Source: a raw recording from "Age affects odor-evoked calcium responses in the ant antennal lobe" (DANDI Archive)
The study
The authors image odour responses in the antennal lobe of living clonal raider ants (Ooceraea biroi) and ask whether odour coding differs between young, nurse-like (about two weeks) and older, forager-like (about two months) workers. Ants received five general odorants or two alarm pheromones, at 3% or 48% in paraffin oil, or the solvent alone.

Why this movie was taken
It is one recording of this collection, not chosen for what it shows. A 60-day-old worker (clonal line B; ie1-DsRed, ObirOrco-QF2, 15xQUAS-GCaMP6s) gets 48% propionic acid, a general odorant, triggered from 2.4 to 7.4 s. GCaMP6s reports calcium in olfactory sensory axons in the glomeruli. Two-photon, right lobe; up is lateral, right anterior, though the picture may be rotated or mirrored. Top: mean of 4 planes, 25-70 µm deep; bottom: 85-130 µm; glomeruli outside these are missed. Left: fluorescence, contrast set per row. Right: dF/F against the first 3 volumes (dark grey no change, brighter a rise). 40 volumes, 1.21 s apart, 0-47.18 s; 0.385 µm per pixel. Aligned in x and y only: depth shifts can cause flicker or mottling, bleaching slow dimming.

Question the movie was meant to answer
Does calcium in the antennal lobe change around the odour, and if so where, when and for how long?

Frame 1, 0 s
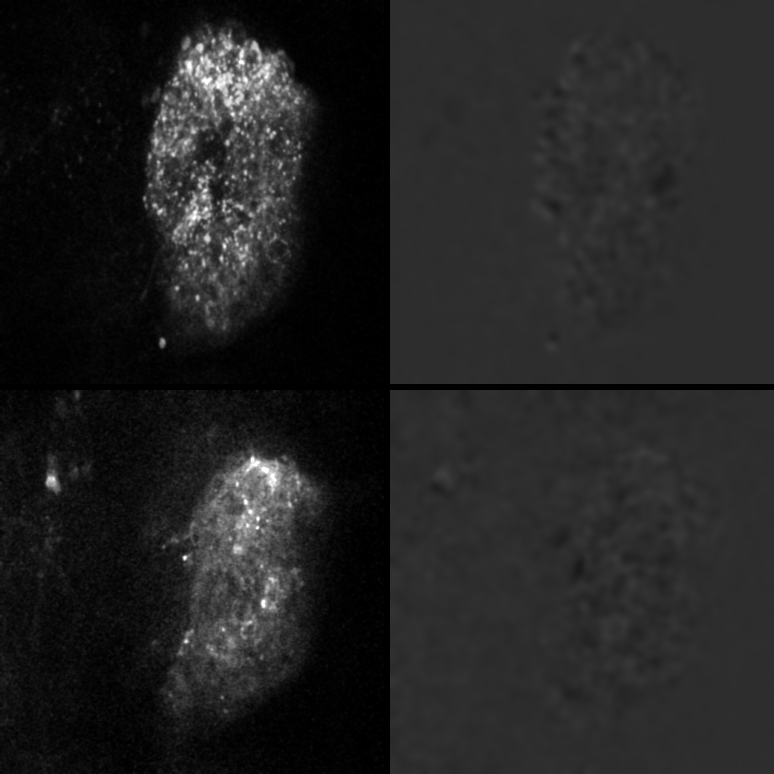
The ant's right antennal lobe is at rest before the odour arrives. Olfactory sensory neurons in the antenna send their axons here and sort them by receptor into glomeruli, several hundred in this species. There they synapse onto projection neurons and local interneurons, neither of which is labelled. Odorant binding to a receptor-Orco channel depolarises the neuron, spikes travel down the axon, and calcium enters the terminals, where GCaMP6s brightens. An odour should therefore appear as a set of active glomeruli.

Resting GCaMP6s already outlines the elongated lobe at both depths. Its dense bright puncta are probably axon branches and varicosities, and the dark gaps in the shallower planes are probably tissue with few labelled axons. Individual glomeruli are hard to separate at rest.

The dF/F maps are nearly flat, with only fine mottling at the lobe edge that fits slight movement. This volume belongs to its own baseline, so flatness is partly built in and does not prove silence.

Propionic acid at 48% will test which inputs respond and how long their calcium stays raised. In other insects, acids are often detected by ionotropic receptors; neurons relying on those without Orco would be invisible here.

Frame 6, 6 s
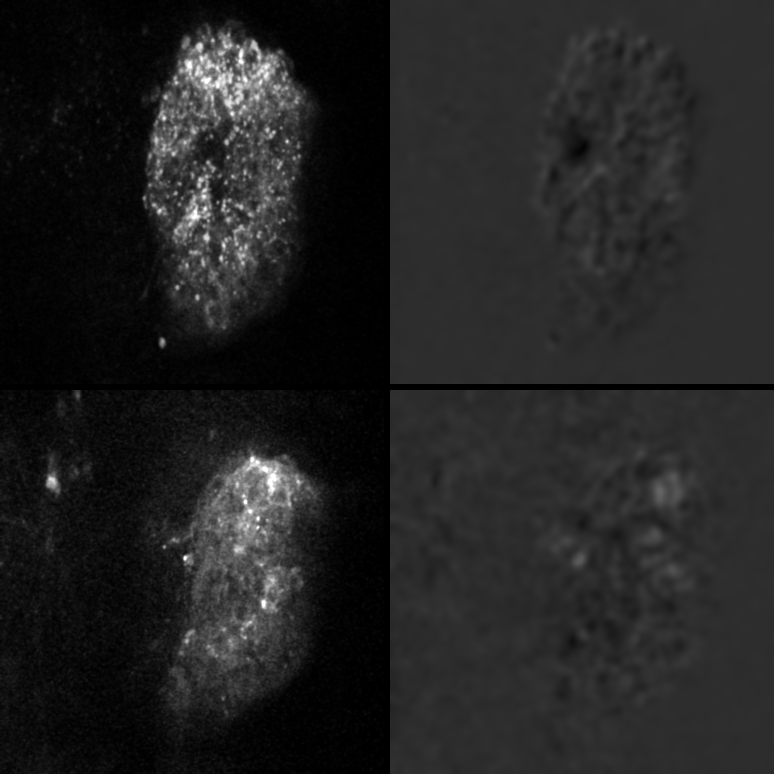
Calcium may be starting to rise in a few deep olfactory sensory inputs, about 3.6 s after the odour was triggered. By 6 s, a compact patch roughly 15 µm across, about the size expected of one glomerulus or a small cluster, has brightened by about a fifth near the lateral-anterior end of the deeper planes. It was not distinct at 4 or 5 s. Weaker spots lie just medial to it. If this is a response, odour travel to the antenna and the slow rise of GCaMP6s could both add to the delay.

The evidence is still one volume. Mottling spread through both depths from 4 s, which suggests a slight tissue or depth shift. The small spots at the posterior edge were faintly present at about 2.4 s, too early to attribute confidently to odour.

In the shallower planes no clear rise stands out, but a glomerulus-sized spot in the posterolateral lobe darkens step by step from 4 s, to about 14% below baseline at 6 s. Reduced resting calcium in those axons is possible: odours can suppress the basal firing of sensory neurons in flies (PMC5676773). A local shift, which began in the same volumes, is the alternative. Persistence of either patch would support odour-driven input.

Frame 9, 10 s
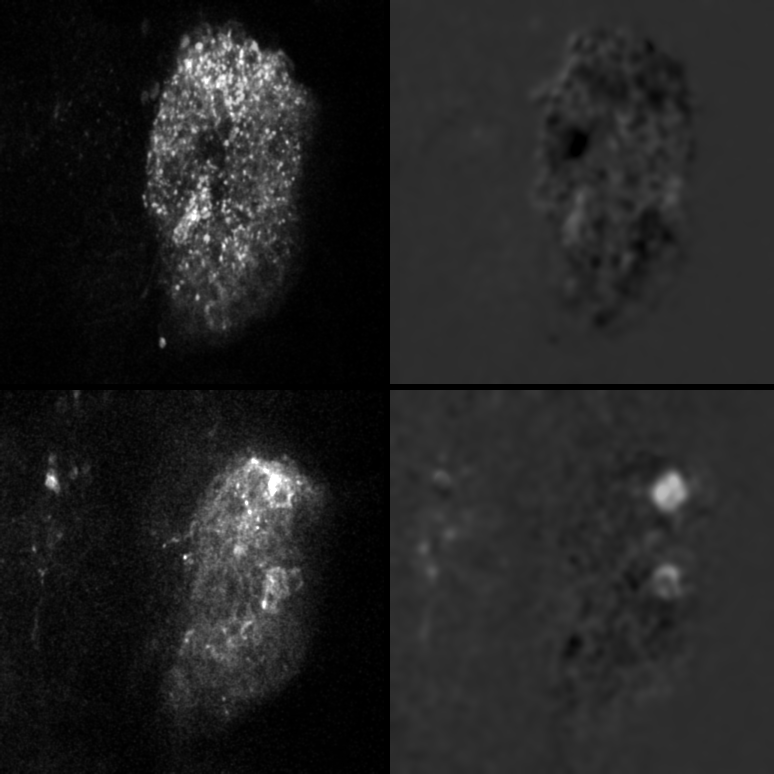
Olfactory sensory axons in two deep glomeruli are now clearly responding, so the tentative rise at 6 s was real. The lateral-anterior glomerulus strengthened in every volume, to about 70% above baseline, and stayed in place while its surroundings dimmed slightly, which a depth shift alone would not easily produce. About 32 µm medial to it, a second, weaker glomerulus emerged by 7 s and formed a ring by 8 s, while mottling elsewhere in the deep lobe did not increase. Its active terminals may lie mainly around the rim, as sensory axons do in honeybee glomeruli.

Both remain raised at 10 s, over 2 s after the trigger ended. Lingering acid, continued firing and slow GCaMP6s decay could all contribute. Such confined input suggests that few Orco-dependent receptor types within these depths are excited, even at 48%; in another trial 3-hexanone excites many glomeruli in this same lobe, so the labelling would show a broader response.

The spots at the posterior edge have faded, so they were probably movement. Fine processes posterior to the lobe brightened from 8 s; activity or a depth shift could explain this. In the shallow planes no compact rise appears, but the posterolateral glomerulus-sized patch darkens further, to about 22% below baseline. It has deepened in every volume since 4 s and recurs after odour onset in other trials of this ant, so reduced calcium in those axons is plausible.

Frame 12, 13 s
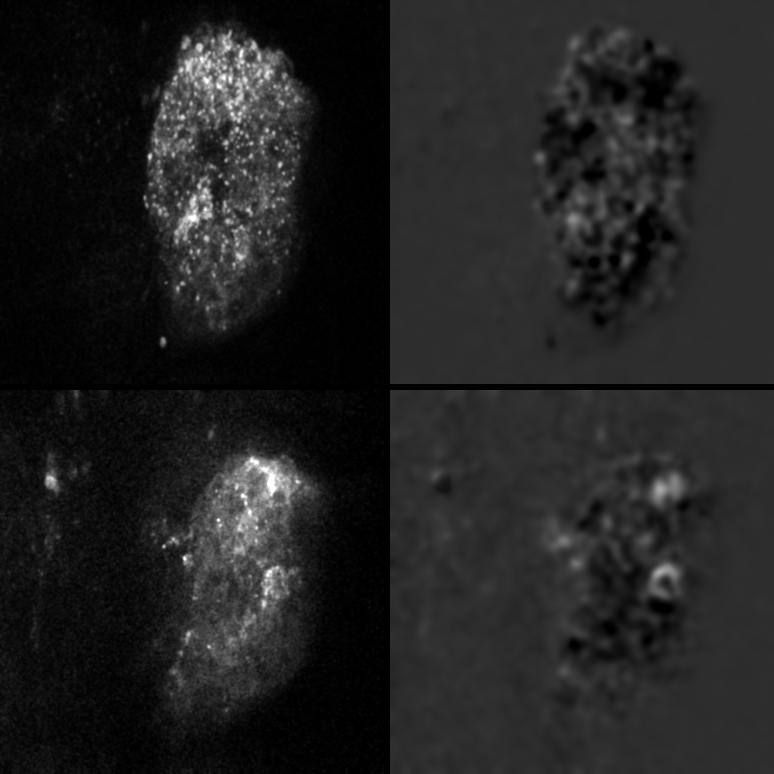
Calcium is now falling in the lateral-anterior glomerulus, while the medial one has not clearly begun to recover. The lateral signal was strongest around 10 s, then weakened volume by volume to little more than half its peak and broke into separate spots by 13 s, 5-6 s after the trigger ended. Sensory firing is probably subsiding as acid clears, with calcium extrusion and slow GCaMP6s unbinding setting the pace. The medial glomerulus brightened once more to a maximum near 11 s and then held, so its receptor neurons may peak slightly later or keep firing longer.

That difference is uncertain because the brain is probably shifting in depth: mottling deepens across both levels, and a dark band borders the ring's medial side. The shift could break up the lateral patch and sharpen the ring, making the ring weaker evidence for rim-confined terminals.

The posterior processes have faded, and the spots at the lobe's posterior edge reappeared as mottling grew, favouring movement for both. In the shallow planes, glomerulus-sized patches near the anterior-lateral edge now dim by roughly 10-15%. Suppressed resting firing or presynaptic inhibition could do this, but movement has grown in these planes too and weak changes are hard to separate from it.

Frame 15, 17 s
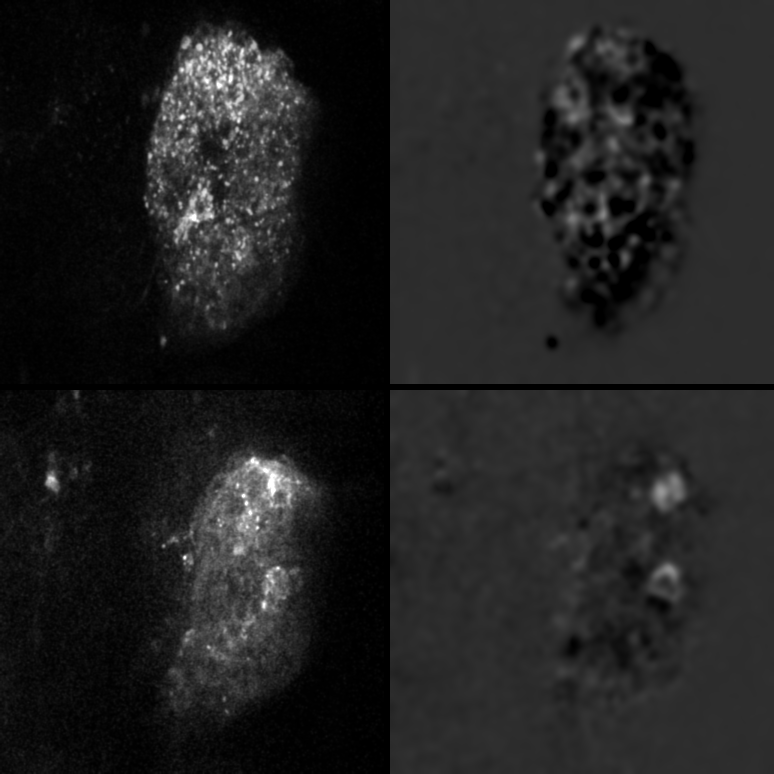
Calcium remains raised in both deep glomeruli nearly 10 s after the odour trigger ended, but the medial one is now falling. Its ring dims from 14 to 17 s and keeps its shape, while the lateral-anterior glomerulus holds at about half its peak rise and looks more compact again. The broken outline at 13 s was therefore probably movement, but the loss of about half the lateral signal since 10 s is real. GCaMP6s unbinding alone usually takes a second or two, so the persistence suggests that residual acid, continued receptor-neuron firing or slow calcium clearance also contributes.

The deep mottling softens while both responses stay in place, supporting real calcium signals. In the shallow planes, dark mottling instead deepens, and a small labelled structure just medial to the lobe fades steadily; together these suggest that shallow tissue is drifting out of its original depth, not that axons fall silent across the lobe. The anterior-lateral glomeruli, however, stay about a tenth to a fifth below baseline, more than the lobe as a whole, so some local suppression may lie beneath the movement. A faint ring strengthens near the shallow lobe's posterolateral edge, but it could be a late, weak glomerular response or displaced axons.

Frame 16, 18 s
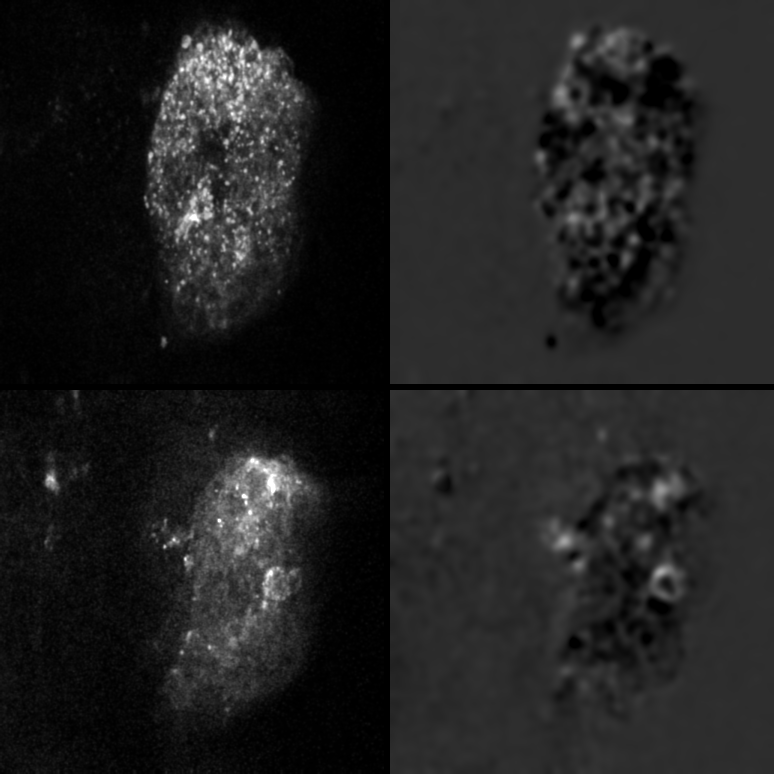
The brain has probably shifted in depth again, so this single volume says little about whether odour-driven calcium rose or fell. Within 1.2 s, dark and bright mottling spreads through the deep lobe, and the processes just posterior to it come sharply into view in the fluorescence itself. Those processes brightened once before and faded, so their return, together with lobe-wide mottling, points to movement rather than a late burst of firing. Muscle activity or haemolymph pumping could be the cause, but neither is visible.

The lateral-anterior glomerulus looks weaker and patchier while the medial rim becomes sharper and more complete, much as at 13 s. The medial glomerulus as a whole is no brighter than at 17 s, so its rim has come into better focus rather than gained calcium. Both glomeruli still stand out in place, over 10 s after the trigger ended, so some calcium elevation probably remains. The shallow planes show no compact rise that can be read through the mottling.

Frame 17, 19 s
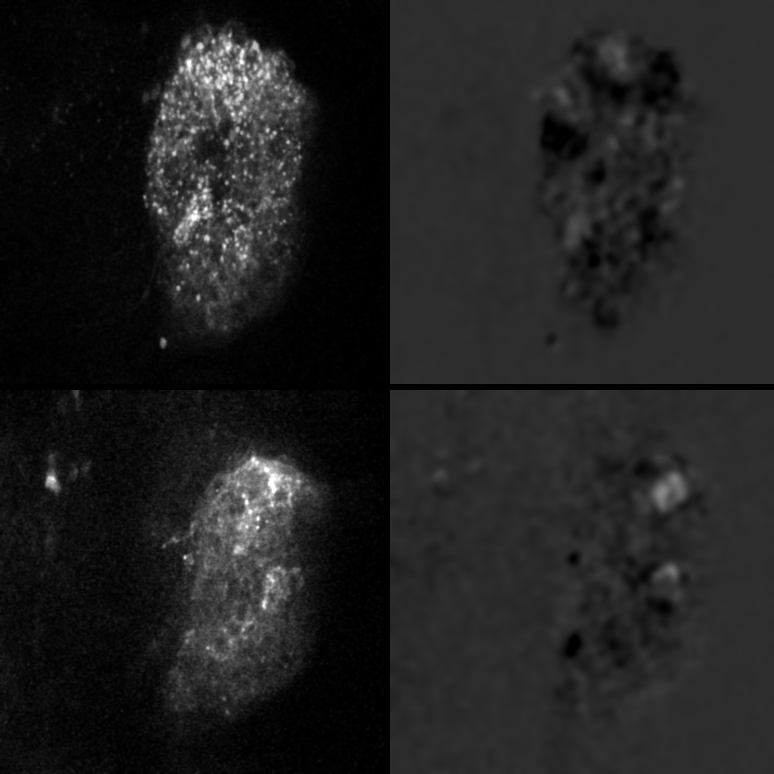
The brain has probably moved back toward its original depth, and calcium still looks raised in both responding glomeruli nearly 12 s after the odour trigger ended. Deep mottling has largely cleared and the bright posterior processes have dropped back within one volume, too briefly to suggest a lasting response and consistent with the movement I proposed at 18 s.

The lateral-anterior glomerulus is again compact and bright, so its axons had not suddenly recovered at 18 s. The medial glomerulus has lost most of its ring, keeping a weaker arc on its lateral side, which supports the slow decline reported at 17 s. Both now stand at about half their peak rise, so there is no sign here that one receptor-neuron population recovers faster.

The shallow planes become readable as their mottling eases. A patch near the posterolateral edge stays dark, about a quarter below baseline, and the anterior-lateral glomeruli are still dim, while a patch at the lateral tip has begun to brighten. Their puncta stay recognisable while dimming or brightening, which favours calcium changes over displacement: suppressed input in some glomeruli and a delayed rise in another. A remaining depth offset is not excluded.

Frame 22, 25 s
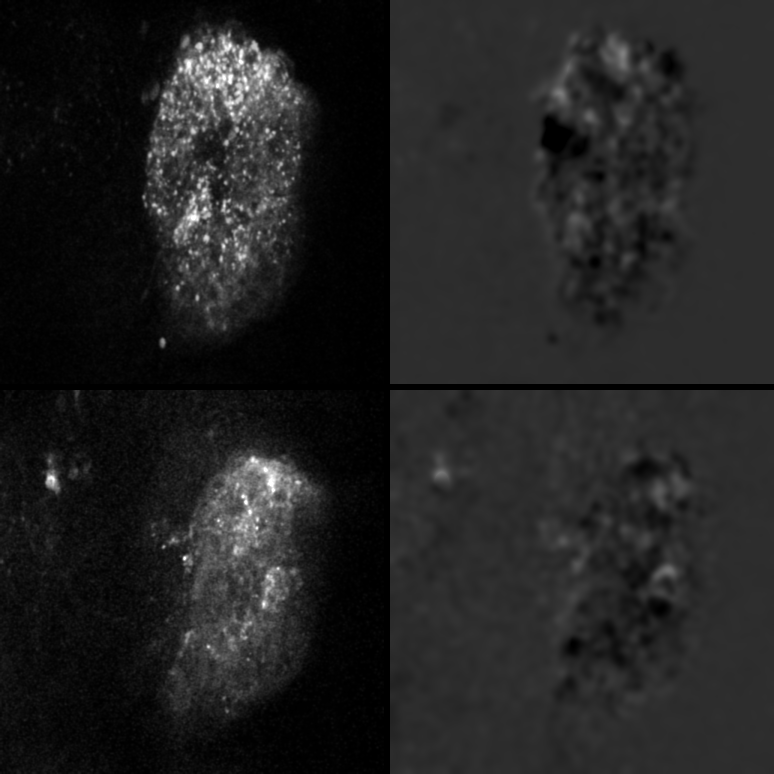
Calcium in the lateral-anterior glomerulus is now returning toward baseline, 18 s after the odour trigger ended. Its axons dim steadily, from about a third above baseline at 19 s to a quarter at 22 s and a tenth at 25 s, leaving weak, separate patches. Slowly clearing acid or prolonged receptor-neuron firing, followed by calcium removal, would fit this. Some of the last drop may be movement, since mottling and the posterior-edge spots return at 25 s, as they did briefly at 21 s.

The medial glomerulus keeps its lateral arc with only a slow decline. The arc is weak evidence for continued firing, however: a persistent dark patch borders it medially, a pairing that displaced axons could produce. A labelled structure well posterior to the lobe brightens at 24-25 s, probably through a depth shift.

In the shallow planes, the glomerulus at the lateral tip brightens further, to about 27% above baseline, and the anterior-lateral glomeruli climb back from their earlier dimming while the posterolateral patch stays dark. These courses run smoothly through the bursts of mottling and nearly repeat in a second propionic acid trial in this ant, but not with 3-hexanone. Delayed, odour-linked calcium changes are therefore likelier than drift, although the cause is not shown.

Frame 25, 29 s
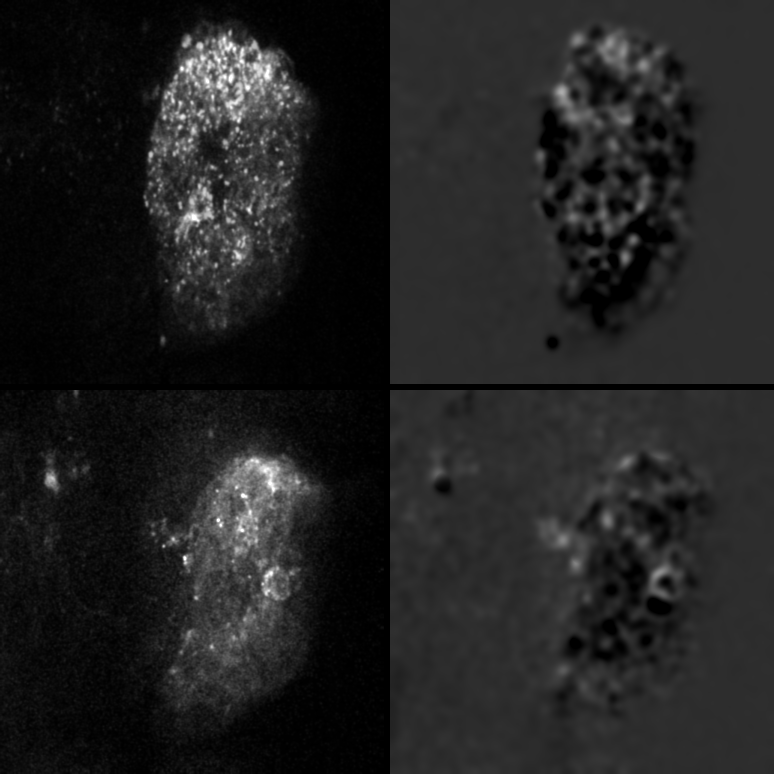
The brain probably shifts abruptly in depth between 28 and 29 s, the deep planes having begun to mottle by 28 s, so most of the fast change here is not calcium. Dark and bright mottling spreads through both levels, the small structure medial to the shallow lobe nearly disappears, and the spot well posterior to the deep lobe flips from bright to dark. Olfactory sensory axons across the lobe are unlikely to fall silent together over 20 s after the odour.

The lateral-anterior glomerulus stays faint through 28 s and has no compact signal at 29 s, which fits its return toward baseline.

The medial glomerulus now appears in the fluorescence itself as a round structure about 14 µm across, with a bright rim and darker core. Its labelled axons therefore probably do lie mostly around the rim. Because this ring has repeatedly sharpened as the posterior processes brightened, much of its present signal may be displaced anatomy; that does not apply to its first rise from 7 to 10 s, when the deep lobe was calm.

Beneath the movement, the shallow anterior-lateral glomeruli that had dimmed have risen above baseline, joining the lateral-tip patch. Sensory axons released from suppression could overshoot in this way, but this late rise has not been traced to firing.

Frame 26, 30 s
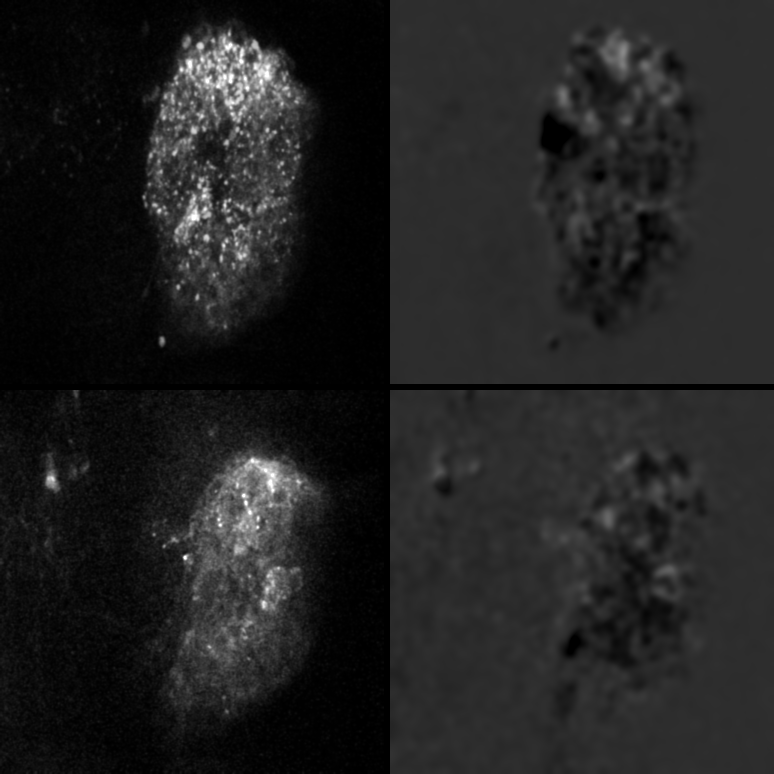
The brain has probably moved most of the way back toward its original depth, so the recovery seen here is mostly of tissue position rather than calcium. Within one volume the mottling softens at both levels, the small structure medial to the shallow lobe regains its brightness, and the processes posterior to the deep lobe dim.

The medial glomerulus loses its crisp rim and becomes a patchy cluster in the fluorescence itself, while the dark area bordering it medially largely disappears. Bright and dark sides fading together supports displaced axons as the source of much of its signal at this stage, though a weak rise persists. The lateral-anterior glomerulus shows no compact signal even as movement eases, strengthening the case that its calcium is near baseline, about 23 s after the trigger ended.

In the shallow planes, the posterolateral patch stands out dark, as at 19 s, and the patches at the lateral end stay bright. Both keep nearly the same strength before, during and after the shift at 29 s, so they do not simply follow tissue position. Lasting suppression of some sensory terminals and delayed calcium entry in others would fit.

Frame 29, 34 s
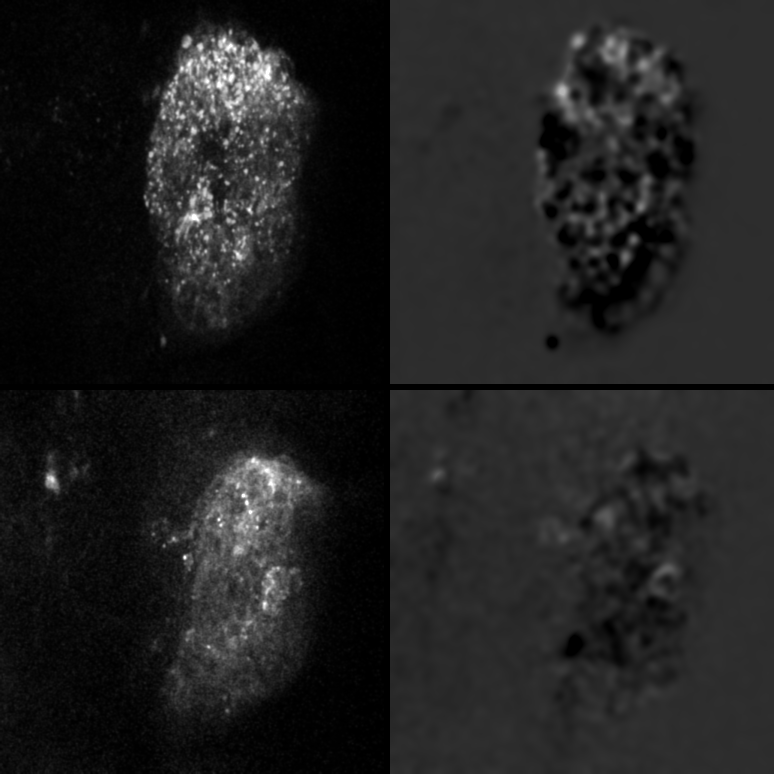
Calcium probably stays raised in the shallow lateral glomeruli while no new response appears in the deep lobe. At the calm volume of 33 s the lateral-tip and anterior-lateral patches are about 15-30% above baseline, some 25 s after the trigger ended, and the posterolateral patch remains dark. Because these areas are compact and hold through movement, a simple tilt explains them poorly; late calcium entry is likelier, but its cause is unknown.

The brain is also making brief depth movements, some too short to affect both levels equally. At 31 s the deep planes become strongly mottled while the shallow ones change less, then settle by 33 s. At 34 s the shallow planes are disrupted instead, and the small structure medial to the lobe dims sharply. The two levels are probably scanned at different moments within a volume, so a quick movement could catch only one. The coarse darkening across the middle and medial shallow lobe at 34 s belongs to that movement; widespread inhibition of sensory terminals is less likely.

The medial glomerulus forms a crisp ring at 31 s as the posterior processes brighten, then keeps only a weak arc, tying much of its late signal to position. That arc survives even in the calmer volume at 33 s, so slight residual calcium remains possible. The lateral-anterior glomerulus shows no compact signal, consistent with recovery.

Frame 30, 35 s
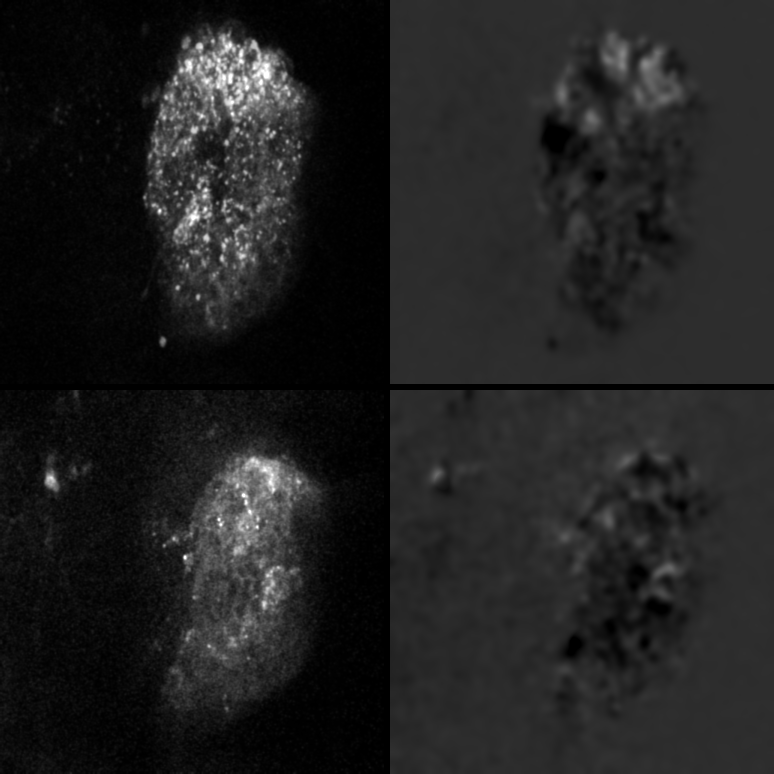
The shallow lobe has probably moved back toward its original depth, so its sensory axons had not fallen silent at 34 s. Within one volume the coarse dark mottling clears from the middle and medial lobe, and the small structure medial to it regains most of its brightness.

Two or three glomerulus-sized patches at the shallow lobe's lateral end stay bright as the rest settles, and the anterior one is now more compact. The posterolateral patch beside them stays strongly dark, as at 19 and 30 s. Real calcium changes are therefore likelier than a depth offset, nearly 28 s after the trigger ended: sensory axons in flies can show responses after odour offset (PMC5960692), and spontaneous activity is less likely because the same glomeruli brighten late in a second trial with this acid. A slow local displacement cannot be fully excluded.

The deep lobe becomes more mottled instead. The medial glomerulus's ring breaks into arcs flanked by dark spots, as displaced axons would look, and the lateral-anterior glomerulus shows no compact rise.

